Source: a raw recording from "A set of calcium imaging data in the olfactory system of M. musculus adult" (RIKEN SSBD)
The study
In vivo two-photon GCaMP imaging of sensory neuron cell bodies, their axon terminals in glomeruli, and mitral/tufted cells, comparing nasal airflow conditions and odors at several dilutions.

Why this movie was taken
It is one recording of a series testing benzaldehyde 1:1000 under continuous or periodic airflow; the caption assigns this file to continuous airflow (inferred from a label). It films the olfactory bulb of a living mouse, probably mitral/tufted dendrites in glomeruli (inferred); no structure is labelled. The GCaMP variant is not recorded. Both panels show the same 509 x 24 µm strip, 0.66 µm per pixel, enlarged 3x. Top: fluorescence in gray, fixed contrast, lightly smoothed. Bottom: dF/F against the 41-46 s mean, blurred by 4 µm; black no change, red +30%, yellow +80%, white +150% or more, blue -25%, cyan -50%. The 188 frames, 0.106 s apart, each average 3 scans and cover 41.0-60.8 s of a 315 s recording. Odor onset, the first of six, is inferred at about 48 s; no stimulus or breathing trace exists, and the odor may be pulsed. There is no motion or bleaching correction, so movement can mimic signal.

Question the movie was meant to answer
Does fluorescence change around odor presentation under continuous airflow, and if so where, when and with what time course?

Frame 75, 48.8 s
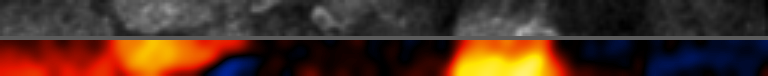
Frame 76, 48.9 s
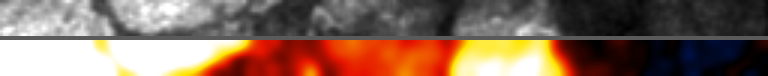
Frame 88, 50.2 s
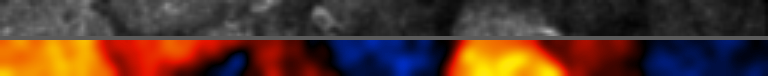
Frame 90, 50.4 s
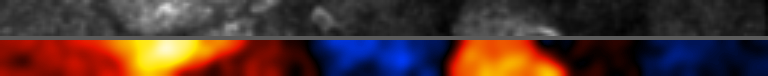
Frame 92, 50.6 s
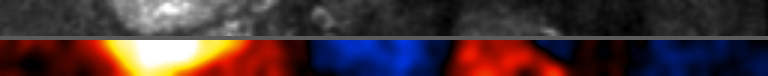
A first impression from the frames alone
The first strongly excited glomerulus switches to deep suppression that outlasts all strong excitation. Seen: this territory is the strongest at 48.8 s, stays high through the bursts, crosses baseline at about 50.8 s and falls to about 28-29% below it by 52.6-53.7 s. It is still about 5% low at 60.8 s. The low area has nearly the same borders as the excited area, and the tissue on either side is not suppressed with it. Known: a dF/F drop this large needs a substantial resting signal to lose, from either resting calcium or resting indicator fluorescence. Inference: this glomerulus has tonic drive at rest, which is removed after strong activation by adapted sensory release, presynaptic inhibition or slow postsynaptic inhibition. One odor pulse may therefore leave this channel less sensitive for about 10 s.

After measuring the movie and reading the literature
One smell relay goes dark after responding
In a mouse's smell centre, one round relay station out of four that responded strongly to a benzaldehyde presentation then dropped well below its resting brightness for about nine seconds, in both of the two recordings that could be opened.

The cause cannot be tested here: no sensory-axon or glutamate signal, no drug, no stimulus times, and one of six presentations per recording.

What is seen is solid but small. Glomeruli are relay stations where sensory axons meet mitral/tufted dendrites. One glomerulus-like territory is among the first to respond at 48.8 s, then falls below its resting brightness: -28% dF/F at 53.4 s, -7% after 60 s, recovery time constant near 5 s. The companion movie, periodic airflow and apparently the same field (image correlation 0.91), shows the same at -27% with about 6 s. That is 2 of 2 movies. Excited and suppressed borders agree within three display pixels, all 32 sub-blocks are low in both movies, and distant windows are not.

A count speaks against the reader's causal wording. Only 1 of 4 strongly excited territories has a deep trough, and two others peaked higher without one, in each movie. Strong excitation is therefore not sufficient; something specific to this glomerulus matters. The neighbour left of the gap dips mildly and briefly, and a weak elevation persists far left, so 'outlasts strong excitation' is the right wording.

The airflow rhythm gives a partial test of reduced drive. In the periodic movie the glomerulus's rhythm falls to 0.12 of its earlier amplitude and returns to 0.71, while the bright neighbour stays near 1 from 52.7 s. Against this, relative to its own mean the rhythm is clearly low only until about 54.5 s on the displayed scale; afterwards it scales with brightness, as indicator nonlinearity or simple dimming could do. Two other strongly excited territories also lose about half their rhythm, with means near baseline. So rhythm loss follows strong excitation in 3 of 3 rhythm-following territories but does not explain the trough. Reduced sensory drive remains my first choice at about 45%; postsynaptic inhibition is close behind. Lower odor sensitivity is untested.

Could processing make it? Each frame averages three scans, which is fast enough for a 0.6 s rhythm and cannot create a nine-second local dip. Offset and black level change depth (-28% or -77%), not presence. The 20 s excerpt hides full recovery and the other presentations. The strip is one optical plane; axial motion is unlikely, but not correctable, and neighbour texture correlation dips slightly (0.983 to 0.957).

Nearest paper opened: PMC8059884, with 3.5% biphasic glomerular responses. New here is only the slow repeated trough in one glomerulus and a lead on rhythm loss. The likely source paper was not accessible and may plot it.

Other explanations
1. Postsynaptic inhibition or afterhyperpolarisation of mitral/tufted cells, with indicator nonlinearity (about 30%, inferred). FOR: mean and rhythm scale together after about 54.5 s. AGAINST: nine seconds is long (general knowledge); PMC8059884 links calcium suppression mostly to less glutamate.
2. Lateral inhibition from the still-active B (about 15%, inferred). FOR: T falls while B is re-excited, and both run later in the periodic movie. AGAINST: T is still -0.54 (main, B -0.03) and -0.62 at 57 s (periodic, B 0.04); C and E are not suppressed then.
3. Direct receptor inhibition by benzaldehyde after excitation (about 5%): no test available. It would explain why 1 of 4 territories shows it.
4. Focus shift, axial motion or shadow (about 3%). FOR: neighbour texture correlation dips to 0.957 in main; no axial correction possible. AGAINST: sharp glomerular borders, 32 of 32 sub-blocks low, repeats, neighbours unaffected.
5. Bleaching or display (about 2%): recovers and is local. Display scaling changes depth, not presence.

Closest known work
NEAREST, opened (passages): PMC8059884: glutamate and calcium imaging on mitral/tufted dendrites; biphasic (excited and suppressed) glutamate responses in 26 of 748 glomerulus-odor pairs (3.5%); calcium suppression nearly always accompanied by glutamate suppression. SAME: glomerular falls below baseline, some with excitation in the same glomerulus. LEFT AS NEW: only the detail of one glomerulus, a roughly 9 s trough with 5-6 s recovery that repeats under two airflow regimes, and reduced airflow rhythm in strongly excited territories; neither was found in the passages read.
Others opened (passages): PMC13116878: resting glomerular activity is glomerulus-specific and partly airflow-driven; no post-odor trough in passages read. PMC4585128: 30 s odor lowers later responses for minutes, peripheral; not a baseline fall. PMC11908152: excited and suppressed mitral/tufted glomeruli, benzaldehyde among odors; about concentration. PMC6597857: inhalation-linked suppression, detection depends on baseline activity. PMC7335155: sensory neuron antagonism. PMC4219419, PMC8275716, PMC8127944: less close.
Not opened: PMC6367436 (abstract only).

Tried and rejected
- Strong excitation as sufficient cause: counts against it, 1 of 4 in each movie.
- Mean and rhythm always lost together: rejected, A and B dissociate.
- Rhythm loss beyond proportional dimming: holds for T only to about 54.5 s on the displayed scale; later it depends on the unknown detector floor.
- Rhythm test in main: no airflow rhythm there.
- Bleaching, drift, in-plane motion: unlikely.
- Display-floor clipping as cause of lost rhythm: unlikely, 4% of T pixels at floor in periodic and the dF/F panel agrees (0.086 to 0.013).
- B-driven lateral inhibition alone: unlikely, T outlasts B.
- First lock-in run failed on a file name, rerun as a check.
- Search budget ended: post-response pauses of sensory neurons not searched.

